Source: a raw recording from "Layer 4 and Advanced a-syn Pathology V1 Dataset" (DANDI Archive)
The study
Alpha-synuclein preformed fibrils, which seed Lewy-like aggregates, were injected into mouse primary visual cortex (V1), and neuronal calcium was imaged there in vivo: layer 4 at 3-6 months after injection, and another mouse line at an advanced stage.

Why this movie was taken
It is one of many runs collected to follow V1 activity, not chosen for what it shows. This live Scnn1a-Cre:GCaMP8s mouse was imaged 3 months after injection; the file does not say whether it got fibrils or was a control. GCaMP8s, mainly in layer 4 excitatory neurons, brightens when they fire; it does not label aggregates. Left: two-photon fluorescence. Right: rise above baseline (dF/F against each pixel's 30th percentile), black 0% to white +107%; fine speckle is noise and embossed edges are tissue motion. The run is labelled DG, read as drifting gratings; stimulus times are not stored. The clip is 59.6 s cut from a longer run, 150 frames, each averaging 4 raw frames taken at 10 Hz (about 0.4 s per frame), so fast events are blurred. Frames were rigidly aligned and smoothed. Scale not recorded; the picture may be rotated or mirrored.

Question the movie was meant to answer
How active are layer 4 neurons in V1 during visual stimulation, and which cells change brightness, when and how?

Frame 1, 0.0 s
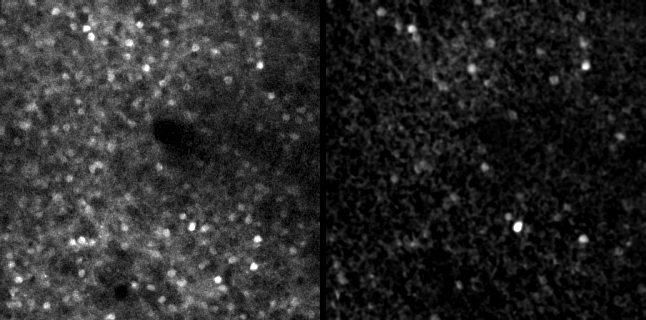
Layer 4 of mouse V1 is the main cortical entry point for visual signals from the thalamus. Its small, densely packed excitatory neurons receive thalamic input, excite one another and pass activity on to layer 2/3, while local inhibition keeps firing sparse. Here Scnn1a-Cre directs GCaMP8s mainly to those excitatory cells. Spikes open voltage-gated calcium channels, and calcium binding brightens the sensor, so a rise reports recent firing, here averaged over about 0.4 s. If gratings are drifting, each neuron should respond best to particular orientations, directions and retinal positions. The run tests how strongly and how selectively this population is recruited; whether this mouse carries fibril-seeded pathology is unknown.

At this moment the population is sparsely active. Hundreds of somata are visible around two unlabelled gaps, probably blood vessels, but only a handful stand clearly above their own baselines. The strongest lies beyond the larger gap, toward the smaller gap's side of the field, and a few others are scattered, with no obvious active cluster. Several somata that are bright in raw fluorescence show little rise, so their brightness probably reflects sensor expression or steady calcium rather than a current burst. One frame cannot separate visually driven from spontaneous firing.

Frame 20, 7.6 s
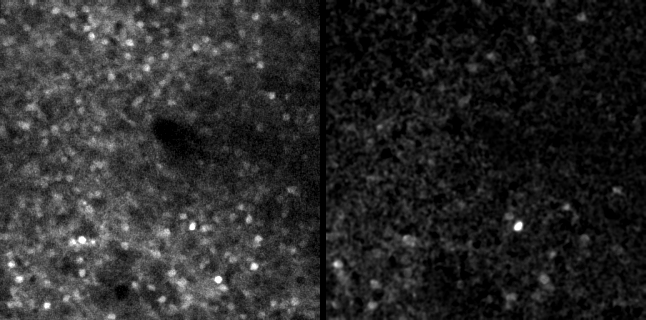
The population passes through a brief broad rise within the first second, after which its active set turns over while a few neurons keep going. Diffuse signal rises across the field at 0.8-1.2 s, most strongly around the smaller gap, and the number of clearly active somata roughly doubles; this is probably neuropil and somata recruited together, though slight tissue motion adds embossed edges. Most cells that stood out at first, on the larger gap's side of the field, weaken within about two seconds. A soma beside the smaller gap brightens at 2.4 s, peaks near 4.0 s and has mostly faded by 6.4 s. Such turnover fits changing stimulus drive or recurrent input reaching different neurons, but without stimulus times spontaneous or arousal-linked firing is equally possible.

The strongest cell stays high in every frame, and it is not alone: a soma in the corner nearest the smaller gap stays up from about 1 s, and several recruited with the broad rise decay only over 3-6 s. In V1 GCaMP8s falls to half within a fraction of a second once a stimulus ends (PMC10060165), so these neurons are probably firing repeatedly, although abnormally sustained calcium cannot be excluded. By 7.6 s most others are near baseline, so activity has become sparser.

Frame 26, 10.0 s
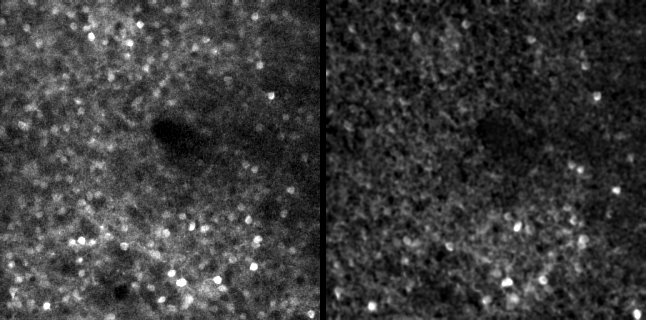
The population moves from sparse firing to a local group response, then to a much stronger broad rise. A soma beyond the strongest cell, away from the larger gap, brightens at 8.4 s. By 8.8 s close neighbours and the diffuse signal between them have joined it, peaking around 9.2 s. Several somata appear as rings, as expected when cytosolic GCaMP is excluded from the nucleus. Shared thalamic input plus mutual excitation probably recruits these neighbours, and the haze probably comes from their dendrites and axons or from out-of-focus cells.

By 10.0 s that local haze no longer stands out, because diffuse signal has jumped across the whole field within one frame, nearly doubling in the rise map and lifting raw fluorescence about a tenth above its usual level in neighbouring frames. One soma of the group stays strong. The rise scales with local brightness, so a uniform background offset is unlikely. Widespread neuropil activity from visual drive or arousal would fit, but a slight focus shift could contribute. The persistent neuron remains high throughout, apparently independent of this recruitment.

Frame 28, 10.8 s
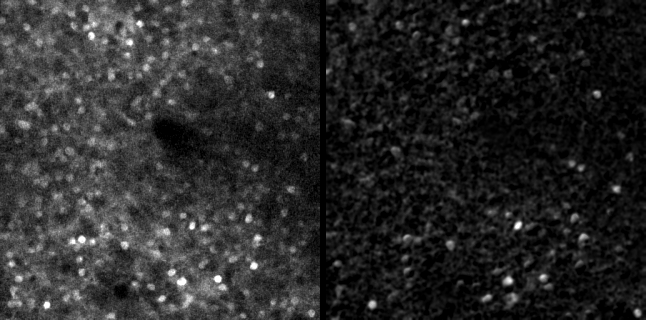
The population returns from a broad rise to scattered somatic activity. The diffuse signal weakens at 10.4 s and has largely gone by 10.8 s, while the persistent neuron and several somata beyond it, away from the larger gap, stay above baseline. Shared drive to the surrounding dendrites and axons has probably ended, leaving the cells that were firing hardest. The speed fits GCaMP8s decay, but by 10.8 s small dark spots have appeared among the somata far from the smaller gap and cell outlines have shifted, so a focus change probably contributes to the drop. Faint new rises at 10.8 s are therefore weak evidence of firing.

One neuron near the smaller gap, on the side facing the larger one, follows its own course. It brightens into a clear ring at 10.4 s as the haze around it falls, then dims by 10.8 s. This opposite change suggests a brief burst of its own, perhaps a response to its preferred stimulus, though spontaneous firing is equally possible.

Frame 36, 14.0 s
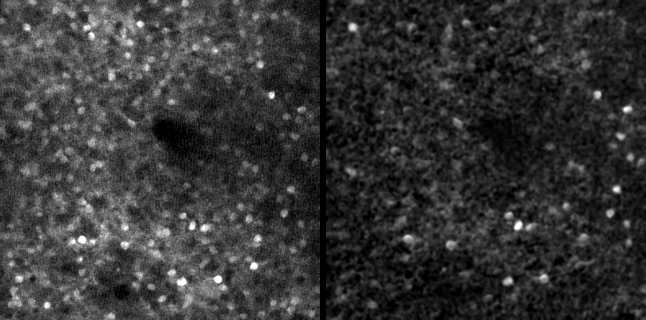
The active set turns over again, passing through a lull before different neurons join. The group beyond the persistent neuron loses several members by 12.0 s, and a soma in the corner past it, still strong at 12.4 s, is back near baseline by 13.6 s. From 12.8 s neurons along the field edge on the persistent neuron's side of the larger gap rise one after another, and by 14.0 s they form a loose, staggered set. In the opposite corner, a single soma jumps between 12.8 and 13.6 s. Changing thalamic drive, for instance a new grating, could recruit these separate cells, but spontaneous firing would also fit.

Two somata between the gaps dim around 12.0-12.4 s and are clear again by 14.0 s, suggesting repeated bursts, although shifting cell outlines mean focus may contribute. A second broad rise peaks at 14.0 s, four seconds after the one at 10.0 s, and it scales with local brightness, so neuropil activity is probably rising too. That interval hints at a repeating drive, but two peaks cannot show it. The persistent neuron remains high through both lull and recovery, strengthening the case for largely independent, sustained firing.

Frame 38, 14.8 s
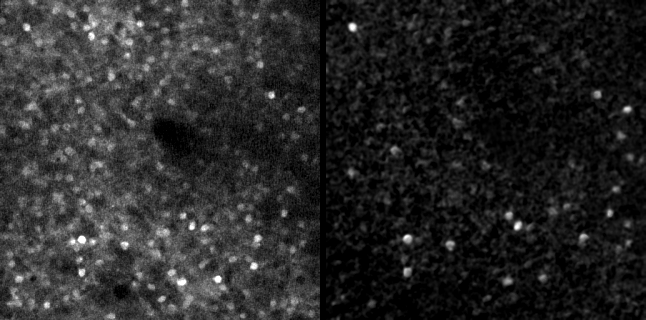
Shared activity subsides over this interval while individual neurons follow separate courses. The diffuse signal drops by 14.4 s and is lower still at 14.8 s, and most of the edge set weakens with it, though some members stay clear. Fading drive would let neuropil and weakly recruited cells decay first. A small focus change could add to this, but cannot easily explain neurons that rise meanwhile.

The soma near the smaller gap, on its side facing the larger one, peaks at 14.4 s and falls by 14.8 s, a brief burst or a peak in ongoing firing. It is probably the cell that burst at 10.4 s; two peaks about 4 s apart could reflect a repeated stimulus, but are too few to show it. Beside the same gap, another soma goes from barely detectable to bright by 14.8 s, and its neighbour strengthens. Their different timing argues for cell-specific input or intrinsic firing over one common surge. The far-corner soma is also strong again.

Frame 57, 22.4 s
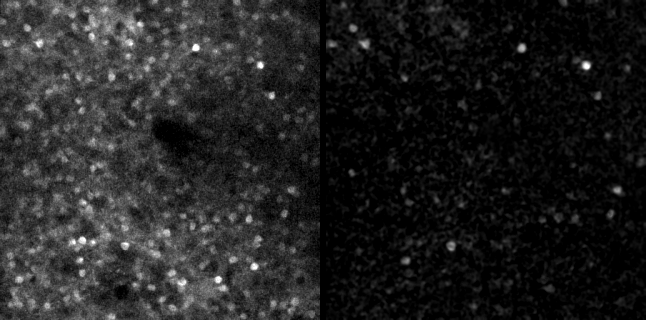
Activity passes from the shared lull into a new active set, led by two neurons on the side of the larger gap away from the smaller one. At 16.0 s most cells are low and neither is clearly active. By 17.2 s one has jumped to a very strong response, the other has risen with it, and several somata on the opposite side also respond. A changed grating could recruit this set, but so could spontaneous firing.

Diffuse signal then spreads at 18.4 s, sparing the larger gap, and is gone by 20.0 s. This resembles the earlier broad rises and is probably neuropil activity, with focus a possible contributor. The two neurons outlast it: the first weakens by 22.4 s, while the second is still strong. Such long responses probably need repeated firing, given GCaMP8s kinetics.

The earlier persistent neuron no longer stands out by 20.0 s, so its elevation was a long episode rather than a fixed state, making permanent calcium overload less likely.

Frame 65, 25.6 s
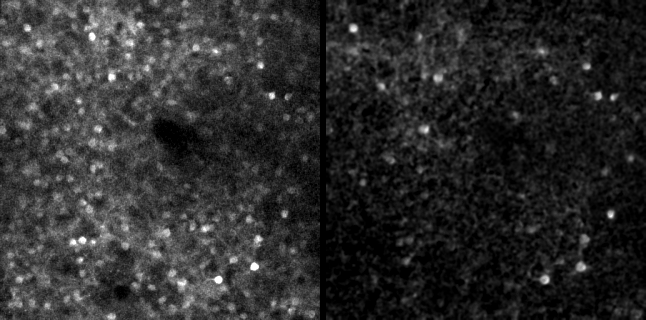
The population drops into another lull and then recruits a mostly new set, with shared and cell-specific activity overlapping. By 24.0 s most neurons have faded. Of the two long responders, the first is nearly gone, while the second falls to roughly half by 24.0 s and then holds, or slightly recovers, through 25.6 s, so it is still firing rather than simply decaying. The soma near the smaller gap, on its side facing the larger one, falls to baseline by 23.6 s, ending another episode.

Recovery is staggered. One neuron along the field edge is already strong at 23.6 s, within the lull, and stays high. At 24.4 s a ring-shaped soma beyond the larger gap, away from the smaller one, lights up, and on the edge side another strengthens, joined clearly by its neighbour at 25.2 s. Diffuse signal is then strongest around the ring-shaped soma, and several other cells jump by 25.6 s. This regional bias suggests local recruitment of neuropil and somata, perhaps by retinotopic or recurrent input, though uneven focus or spontaneous activity could contribute.

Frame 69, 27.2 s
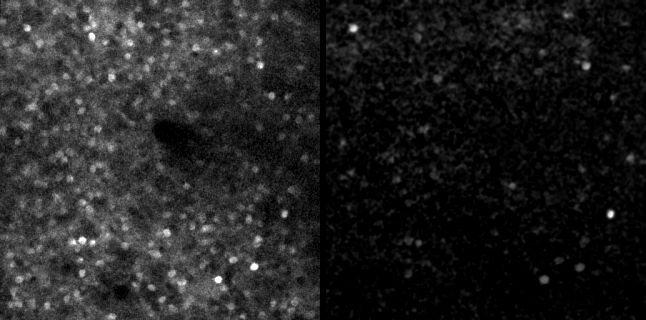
The regional recruitment crests and then collapses into another lull, with neurons dropping out at different rates. Diffuse signal around the ring-shaped soma strengthens further at 26.0 s, while the larger gap stays dark, then fades by 26.8 s; the soma outlasts it but is only faint by 27.2 s. A neighbouring soma between it and the larger gap also declines stepwise after 26.0 s. Fading shared input would fit, with cells that still fire for a while decaying later, although small dark spots among the somata at 27.2 s suggest that focus contributes.

An adjacent pair near the field edge falls sharply between 25.6 and 26.0 s, just as the haze peaks, so its burst probably ended independently. The edge neuron already strong at 23.6 s and a soma in the opposite corner stay high. Their survival argues against a purely optical drop and suggests repeated firing, whether stimulus-driven or spontaneous.

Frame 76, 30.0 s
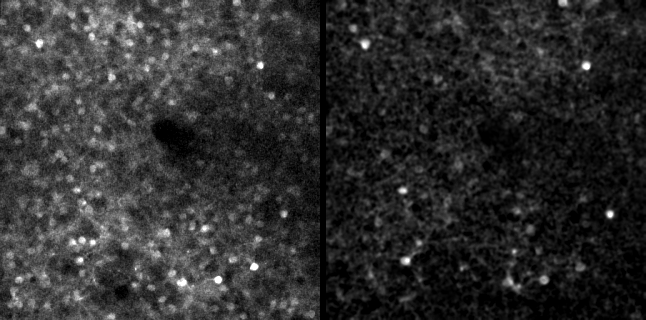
The population passes through its deepest lull so far, then re-enters activity with another broad rise. By 28.0 s almost all somata are at baseline except the edge neuron and the soma in the opposite corner, and the tissue between them dims to about a tenth below its usual level, so ongoing neuropil activity has probably ebbed too. Diffuse signal returns abruptly at 29.6 s and persists at 30.0 s. Common thalamic or recurrent input could drive this neuropil-like rise, but the dark spots among the somata blur at the same time, so a focus shift probably contributes, including to the new thread-like signals near the smaller gap.

Individual neurons still follow their own courses. The edge neuron dims until 29.2 s, then recovers, suggesting renewed firing. The second of the earlier long responders, farther along that edge, had sunk to a trace at 28.0 s and strengthens from 28.8 s, before the haze, so its rise is unlikely to be contamination from it. In the corner, a neighbour becomes strong by 29.6 s while the first soma weakens by 30.0 s. Two somata, one beside the smaller gap and another between the gaps, are bright by 30.0 s. New visual drive or spontaneous recruitment would fit.

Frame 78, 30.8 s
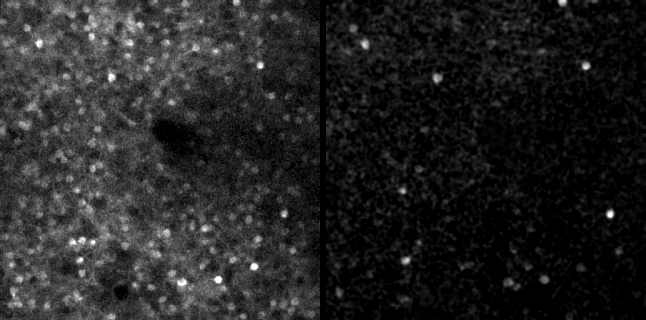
Shared activity subsides again while a few neurons stay active, with the broad rise lasting only about a second. Diffuse signal weakens from 30.4 s and is much lower by 30.8 s, as expected if common drive to dendrites and axons has ended. The smaller gap and the dark spots around it sharpen, and the thread-like signals there fade together, so a return of focus probably accounts for part of the drop.

One soma, on the side of the larger gap away from the smaller one, runs against this trend. It is barely detectable at 30.0 s, clear at 30.4 s and stronger at 30.8 s, so fading haze cannot explain it. It has probably begun its own burst, driven by thalamic or recurrent input or arising spontaneously. The bright soma between the gaps holds through 30.4 s, then weakens, suggesting that its firing is slowing. The strong edge neurons and the recently recruited corner cell remain elevated, consistent with continued firing.

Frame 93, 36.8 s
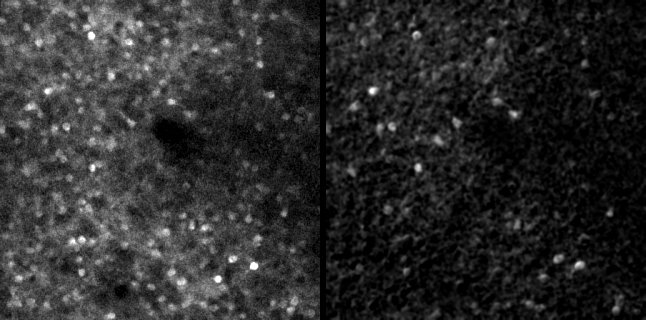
A few neurons lead a long, mostly sparse episode before the active set turns over. By 32.0 s a soma between the gaps, displaced to one side, has jumped from barely detectable to the strongest response in the field. It stays strong through 34.8 s and weakens by 36.0 s, so repeated firing is likelier than a single burst. A soma beside the larger gap also rises by 32.0 s, peaks around 33.2-34.0 s and then declines. Meanwhile the soma that rose at 30.4 s fades, as does the strong edge neuron, suggesting that different cells take over the available thalamic or recurrent drive.

A weak, brief rise of diffuse signal interrupts this phase at 34.0 s, with a few somata on the smaller gap's side joining, and is over by 34.4 s. By 34.8 s the haze has nearly gone, while the leading soma persists. Diffuse signal returns from 35.6 s and is strongest away from the smaller gap by 36.0 s. There, one soma strengthens from weak to bright by 36.8 s and others join. Embossed edges at 36.8 s show tissue motion, so the fainter rises are doubtful, but several of these somata also brighten in raw fluorescence, supporting real firing, visually driven or spontaneous.

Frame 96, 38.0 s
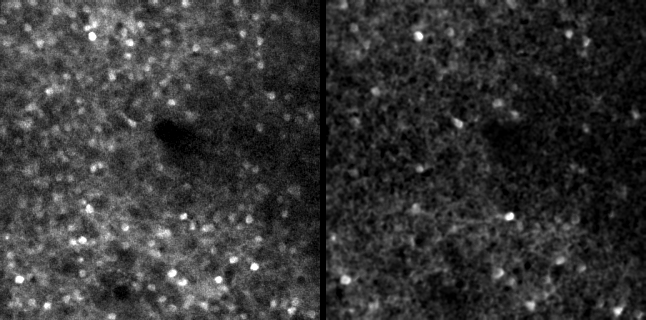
The population exchanges part of its active set within about a second, and shared signal strengthens as new neurons rise. Away from the smaller gap, an adjacent pair fades by 37.2 s, so its burst was brief, but the strongest member there only halves and remains detectable at 38.0 s. The soma that has led since 32.0 s stays strong until 37.6 s and dims by 38.0 s, a much longer episode.

New responders appear at 37.6 s: a soma between the gaps, one beside the smaller gap and another near the field edge. By 38.0 s the first is the strongest responder, and a thin process leading toward it is faintly visible, possibly its dendrite. A far-side soma dips at 37.2 s, then rebounds strongly, as expected for renewed firing.

Diffuse signal rises alongside, with most of the increase on the smaller gap's side, since the opposite side was already raised. Renewed thalamic or recurrent drive could explain both, as could a spontaneous event. Motion at 37.6 s makes the faintest rises uncertain, but the leading somata also brighten in raw fluorescence.

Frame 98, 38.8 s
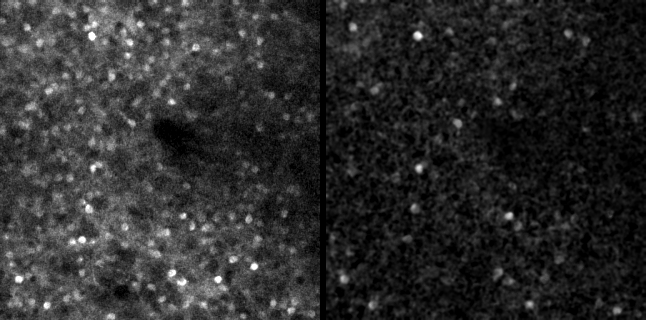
The population loses its shared signal while a few neurons stay active or start new episodes. The diffuse signal persists at 38.4 s and drops sharply by 38.8 s, consistent with common drive to dendrites and axons ending. The smaller gap blurs and a fine process appears beside it in raw fluorescence, so a focus shift probably contributes.

The leading soma between the gaps weakens by 38.8 s, and the process leading toward it fades sooner. If that is its dendrite, faster calcium clearance in a thin branch would fit, although the branch may simply have left focus.

Two somata on the other side of the region between the gaps strengthen at 38.4 s, one more than the other, and another appears near the corner closest to the smaller gap. They remain clear at 38.8 s, against the falling haze, so haze cannot explain them; renewed cell-specific firing is likely, visually driven or spontaneous. The far-side soma that rebounded earlier stays strong, suggesting continued firing.

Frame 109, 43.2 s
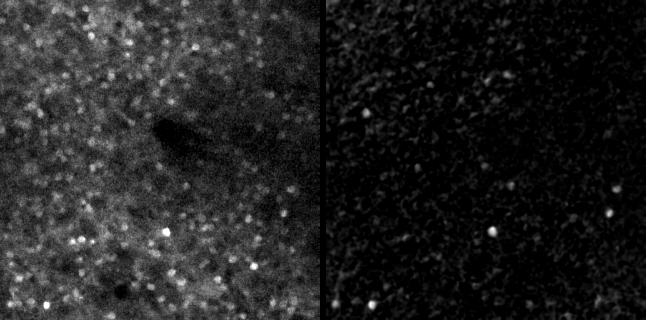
The population becomes sparser while a new set of neurons takes over, with only a modest, regional rise in diffuse signal. The far-side soma fades by 40.4 s, ending its rebound. The soma between the gaps that led from 32.0 s strengthens again at 39.6 s, then declines to a faint trace by 42.4 s, suggesting a renewed burst. Another on the larger gap's far side jumps at 40.0 s, dims from 40.8 s and is nearly gone by 42.4 s.

The replacements start at different times. A field-edge soma lights up by 41.2 s and weakens by 43.2 s. Diffuse signal then rises on the smaller gap's side at 41.6-42.0 s, and between the gaps a different soma switches on with it, from barely detectable at 41.6 s to the strongest in the field by 42.0 s, and remains strong. Two neighbours near the opposite edge strengthen by 42.0 s and persist, perhaps sharing thalamic or recurrent input. Selective visual drive or spontaneous firing would fit.

The corner soma near the smaller gap stays elevated throughout, suggesting repeated firing. Motion at 41.6 and 43.2 s makes fainter rises doubtful, but the new leader also brightens in raw fluorescence.

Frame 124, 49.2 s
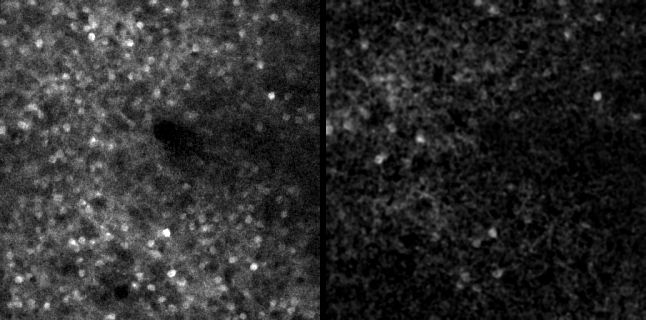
The population sinks into its deepest lull so far, then recruits a new set that ends in a broad rise. By 44.0 s nearly everything is quiet except the leader between the gaps, the field-edge soma and a few weakening cells. The whole field dims to 15-18% below its usual level while cell outlines stay as sharp as before, and the tissue around quiet somata loses a larger fraction than the somata do, so background firing in neuropil has probably ebbed rather than focus being lost. The edge pair and the corner soma fade over the next few seconds. The leader declines slowly but is still detectable at 49.2 s, which probably needs repeated firing.

Diffuse signal reappears first around the smaller gap at 46.0-46.4 s and fades by 47.2 s, so recruitment can stay local. At 48.0 s a soma beyond the larger gap, away from the smaller one, jumps to a strong response, bright in raw fluorescence too, and stays clear. Another on that side is equally abrupt but no longer stands out at 49.2 s.

Only then does diffuse signal spread, strongest between the larger gap and the field edge, where several somata also rise. New visual drive or a spontaneous event could recruit dendrites, axons and somata together. Focus probably contributes to the haze, but the early somatic jumps precede it.

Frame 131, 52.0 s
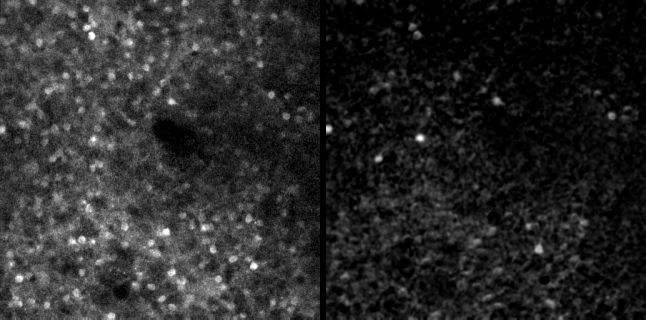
The broad rise collapses into a sparse state in which a few neurons keep firing, and a new set then begins. Diffuse signal between the larger gap and the field edge peaks around 49.6-50.0 s, lingers at 50.4 s and is mostly gone by 51.2 s, as expected if shared drive to dendrites and axons ends.

Within that region, two neighbouring somata brighten sharply by 49.6 s. One peaks near 50.0 s, bright in raw fluorescence too, then declines steadily; the other, nearer the larger gap, is still strong at 52.0 s. A soma at the field edge also persists. They may share the input that drove the haze, but their different decays suggest that each cell's firing then follows its own course. The earlier leader beyond the larger gap has faded by 50.4 s.

At 52.0 s a soma bordering the larger gap and two distant ones newly stand out, while weak haze returns on the smaller gap's side. The shift could reflect a new stimulus or spontaneous recruitment, with focus possibly contributing to the haze.

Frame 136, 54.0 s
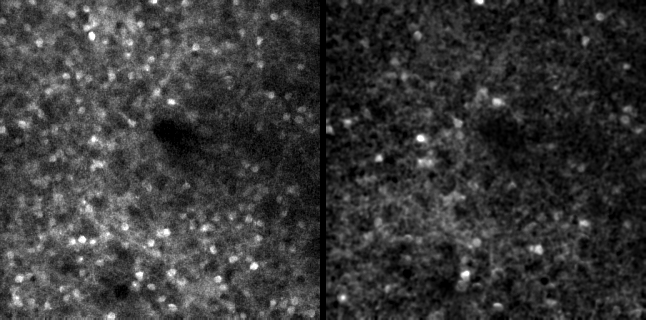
The population quietens only partly and then builds another broad rise, with individual neurons leading it. The weak haze of 52.0 s fades by 52.4 s but lingers on the smaller gap's side. At 52.8 s a soma at the field edge, on the larger gap's side away from the smaller one, appears and stays strong. A soma beside the smaller gap is faint at 53.2 s and bright by 53.6 s, in raw fluorescence too. Diffuse signal builds from 53.6 s and peaks at 54.0 s, four seconds after the 49.6-50.0 s peak. As at 48.0 s, somata start before the haze, so recurrent excitation may help spread activity, though new visual drive would also fit. Thread-like processes sharpen at 54.0 s, so focus probably contributes.

The neuron between the larger gap and the field edge remains high throughout, suggesting sustained firing. A close pair beside it becomes clear only at 54.0 s, and the soma bordering the larger gap dims, then recovers with the broad rise, consistent with renewed input.

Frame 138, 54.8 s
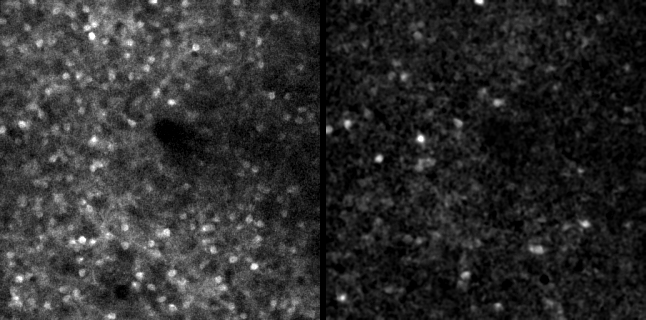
The shared rise subsides in steps, while a sparse set of neurons keeps firing. Diffuse signal drops by about a third by 54.4 s and then lingers at 54.8 s, as expected if common drive to dendrites and axons is weakening without having stopped. Embossed cell edges at 54.4 s and the fading of thread-like processes mean tissue motion or focus probably adds to the first drop.

Neurons recruited with the rise weaken at different rates. A soma between the gaps, near the smaller one, loses its clear response by 54.4 s, while the close pair holds until then and fades by 54.8 s. The soma beside the smaller gap declines by 54.8 s, and the one bordering the larger gap dims too, suggesting slowing or ended bursts.

The neuron between the larger gap and the field edge, its neighbour nearer that edge and the soma at the far field edge stay strong. A soma toward the opposite edge even brightens at 54.4 s as the haze falls, so it probably has cell-specific drive, visual or spontaneous.

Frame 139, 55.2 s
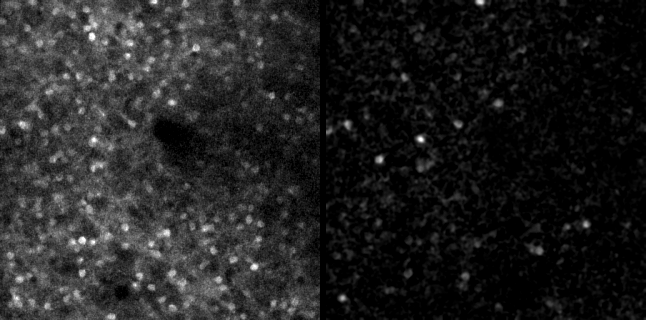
The shared activity now collapses, leaving layer 4 in a sparse state in which most remaining neurons decay and a few hold. The haze still present at 54.8 s has nearly gone across the field by 55.2 s, as expected if drive to dendrites and axons has stopped and GCaMP8s is releasing its calcium. The thread-like processes near the smaller gap also fade in raw fluorescence, so focus probably contributes.

The soma beside the smaller gap dims again. Of two touching somata toward the opposite edge, the one nearer that gap weakens more, suggesting that their firing is not locked together. The neuron between the larger gap and the field edge remains the strongest there, with its neighbour and the far-edge soma still clear. Their survival as the haze falls supports continued firing, visually driven or spontaneous. No strong new responder has appeared.

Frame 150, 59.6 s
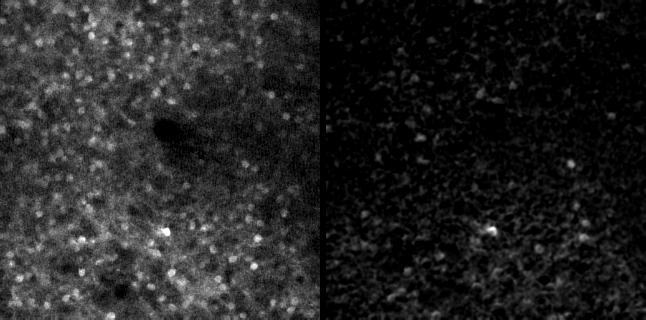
The population sinks into a deep lull, joins one more brief broad rise and ends with a returning leader. By 56.0 s almost every soma is quiet and the whole field is about 15% below its usual level, again with little loss of sharpness, so neuropil activity has probably ebbed as well. The neuron between the larger gap and the field edge still stands out, halves by 57.6 s and lingers at a low level to the end, so its strong calcium was a long firing episode that is waning, although it has not fully recovered.

Diffuse signal returns at 57.6 s, about four seconds after the 54.0 s peak and strongest between the gaps, and is gone by 58.8 s. A soma on the opposite side of the larger gap rises with it, peaks near 58.0 s, dims, and is clear again at 59.6 s, suggesting renewed firing. Common thalamic or recurrent input would fit, with sharpened threads at 58.0 s implying some focus change.

At 59.6 s the soma between the gaps that led from 42.0 s jumps back to the strongest response, brighter in raw fluorescence too, so it has probably begun a new burst, visual or spontaneous. Embossed edges around the smaller gap make the weaker rises there doubtful.

